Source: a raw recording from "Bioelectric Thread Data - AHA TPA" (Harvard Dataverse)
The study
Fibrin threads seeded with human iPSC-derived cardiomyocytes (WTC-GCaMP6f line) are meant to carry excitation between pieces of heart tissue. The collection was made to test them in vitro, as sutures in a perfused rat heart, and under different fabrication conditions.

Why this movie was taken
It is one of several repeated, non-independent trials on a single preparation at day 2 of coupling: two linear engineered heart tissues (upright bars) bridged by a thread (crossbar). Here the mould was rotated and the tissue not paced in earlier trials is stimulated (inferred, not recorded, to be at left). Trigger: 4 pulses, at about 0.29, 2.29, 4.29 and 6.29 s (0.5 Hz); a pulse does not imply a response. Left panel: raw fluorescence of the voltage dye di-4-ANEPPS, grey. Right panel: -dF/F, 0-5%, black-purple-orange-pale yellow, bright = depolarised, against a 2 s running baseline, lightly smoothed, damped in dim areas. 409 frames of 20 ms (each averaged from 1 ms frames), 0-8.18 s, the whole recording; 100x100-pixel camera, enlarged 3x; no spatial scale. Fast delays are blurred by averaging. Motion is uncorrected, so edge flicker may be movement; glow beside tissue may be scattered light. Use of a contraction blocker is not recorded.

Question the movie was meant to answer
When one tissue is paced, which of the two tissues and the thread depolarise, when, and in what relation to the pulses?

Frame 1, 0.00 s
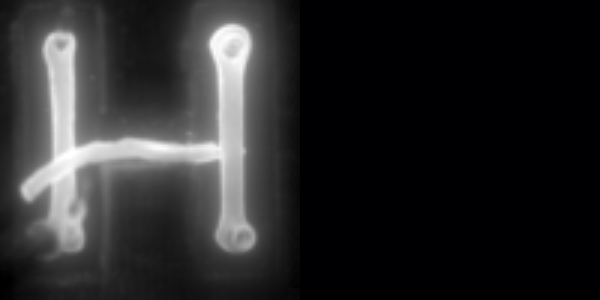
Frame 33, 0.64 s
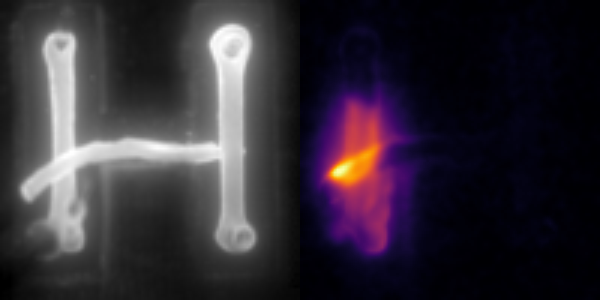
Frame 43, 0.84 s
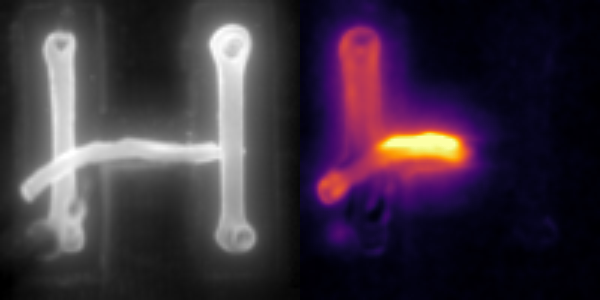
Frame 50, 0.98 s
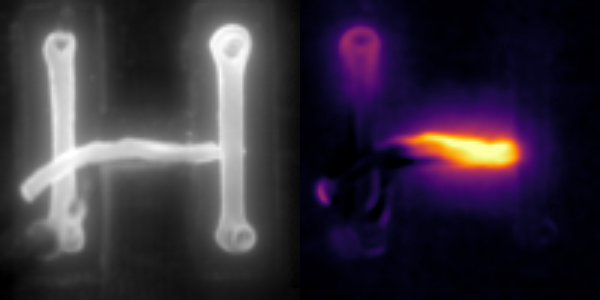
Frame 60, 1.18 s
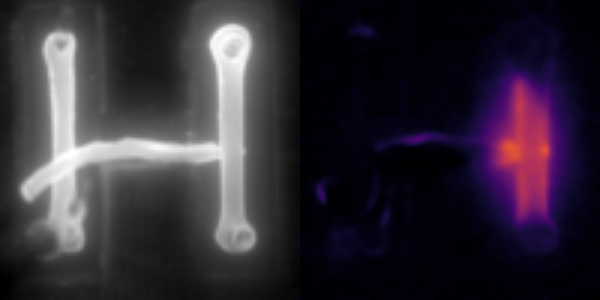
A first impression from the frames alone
The strip's firing coincides with the impulse reaching the thread's far tip, as if the whole embedded segment must depolarise before the strip can be driven. Seen: the thread front reaches the near edge at about 0.97 s and the strip stays silent for about 0.08 s. Strip cells beside the entry and a small far-side spot on a stained nub then light within about a frame of each other, on every beat. The far-edge cells around the spot fire only about 0.1 s later. The spot is brighter than the strip around it (5.13, 5.21, 3.27 s), and a large -dF/F is the thread's signature here. The delay is about what bridge-speed conduction across the strip's width would take. Established: a small source feeding a large resting load can delay or block. Inference: the source may grow as the front invades the embedded thread, and the tip's sealed end may add current, so the strip fires only once enough thread length is active. The usual reading, a fixed delay from sparse gap junctions, would make the coincidence accidental.

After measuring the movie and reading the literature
Buried thread tip fires as the strip fires
In all 12 beats measured, a tiny bump on the strip's far side, probably the thread's buried tip, fired within about 30 thousandths of a second of the strip itself; in all 17 beats running the other way the same bump fired after the thread's entry point, so it looks like a blind end, and nothing here shows that it controls when the strip fires.

What cannot be tested comes first: no experiment here varies the buried length, and beat-to-beat variation is too small to show whether the tip's firing causes the strip's. The causal claim is untested. The timing is also looser than it looked: strip entry minus tip moves from -22 to +28 ms with the threshold used.

An impulse arrives along a thin thread of heart cells and must excite a bulkier strip. The first reader saw a spot on the strip's far side light as the strip began to fire. The spot is real in 12 of 12 beats across three movies. It sits on a stained bump in line with the thread. After neighbouring light is removed it shows an abrupt step lasting 237 ms. It fires 57 ms after the thread reaches the near edge, as thread conduction across the strip would predict, and about 0.1 s before touching far-edge strip cells. By inference it is the thread's buried tip.

Thread glow hides the strip cells at the entry. Extrapolating from visible cells puts strip entry at 80±3 ms and the tip at 82±1 ms at half-height. A held-out test shows the extrapolation runs about 7 ms early. Near-coincidence therefore stands; order does not.

Three earlier movies send excitation the other way through this junction. In 17 of 17 beats the thread starts near its entry edge and the tip follows 34-51 ms later. A sealed end with distributed coupling should have led. Strip cells just upstream fire 143-151 ms (036) or 211-223 ms (042) before the thread, suggesting a weak contact. Against this, downstream near-edge cells fire much closer to the thread, one unpaced beat had a lead of only about 75 ms, and rate and recording order are confounded. Slow strip conduction at the crossing could supply part of the delay. Reverse beats also cannot rule out the idea for forward beats.

Could the processing have made it? Wide-field imaging sums depth and scattered light, and 20 ms averaging blurs order; together these could produce apparent strip silence and exact simultaneity. They would not produce a late, direction-dependent step at the tip.

The record reports only successful propagation; its paper was not found. The nearest work opened maps double upstrokes and step delays at rabbit AV-node and Purkinje junctions. What remains new is one engineered junction, in one preparation, viewed from both directions with its blind tip visible.

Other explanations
1. First reader's idea (whole embedded segment must be active, sealed-end current helps). FOR: half-height times agree to -2±3 ms in 12 of 12 forward beats; source-load theory is established. AGAINST: agreement shifts from -22 to +28 ms with threshold; tip lags in 17 of 17 reverse beats. Untested causally. About 15 %.

2. Little or no junction delay: strip under the glow fires as the thread arrives and spreads at 6-7 ms/px. FOR: y47-54 unreadable; 25 % threshold gives only 25 ms after x74. AGAINST: half-height gives about 55 ms, and the held-out test says extrapolation errs early, not late. About 15 %.

3. The nub is a tag of strip cells. FOR: no depth image. AGAINST: it fires about 0.1 s before the strip cells it touches forward, and after them in reverse (far y42 leads the thread entry by about 105 ms in 036). About 6 %.

4. Scattered or piped light, or edge motion. AGAINST: abrupt step about 80 ms after thread x70, plateau of action-potential length, order follows direction. About 3 %.

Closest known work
Nearest opened: PMC10154624 (passages), optical mapping of rabbit Purkinje-ventricular and AV nodal junctions. Double upstrokes in single pixels mark junctions; Purkinje delays are 3.4-7.8 ms; an atrium-to-AV-node step delay above 40 ms grows with pacing. Same: double upstroke, step delay. Differs: native heart, no blind tip. Left as new: one engineered thread-strip junction seen in both directions, with the tip as a timing marker.

PMC12089142 (passages): Purkinje-muscle source-sink mismatch; the model sets muscle-to-fibre delay at 1-3 ms and fibre-to-muscle at 5-8 ms. Same: thin fibre driving bulk. Differs: here strip-to-thread looks the longer.

PMC12477673 (passages): engineered tissues implanted in rabbit heart, coupling delay 89±50 ms, field coupling modelled. Same: long delays between poorly joined tissues. Differs: intermittent, calcium readout, no thread.

PMC6004416 (passages): cardiomyocyte-seeded fibrin microthreads, 3.7-24 cm/s. Same: thread. Differs: no second tissue.

PMC9007348 (listed in a check, not opened): patch-host activation model; a lead only.

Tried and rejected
- Ordering strip and tip: sign of the difference changes with threshold (25 %: strip first 12/12; 50 %: 9/12; 60 and 75 %: 0/12; steepest slope: 11/12).
- Extrapolation check: predicting y46 from y34-40 errs early by 6.7±1.5 ms.
- Beat-to-beat covariation as a causal test: variation too small.
- Downstream near-edge half-plateau times in reverse were non-monotonic and biased early; replaced by steepest-slope times, which withdrew my earlier claim that both sides of the crossing were depolarised 100 ms or more before the thread.
- Near-edge y42 in reverse, and one far-edge y42 value in 042 (+36 ms): caught the thread step instead of the strip's own rise, not used.
- Per-pixel steepest rise without glow subtraction: frame-locked and glow-contaminated on the thread axis.
- Nub-difference script failed once, rerun as a check.
- Light piping and motion: rejected by the order reversal.

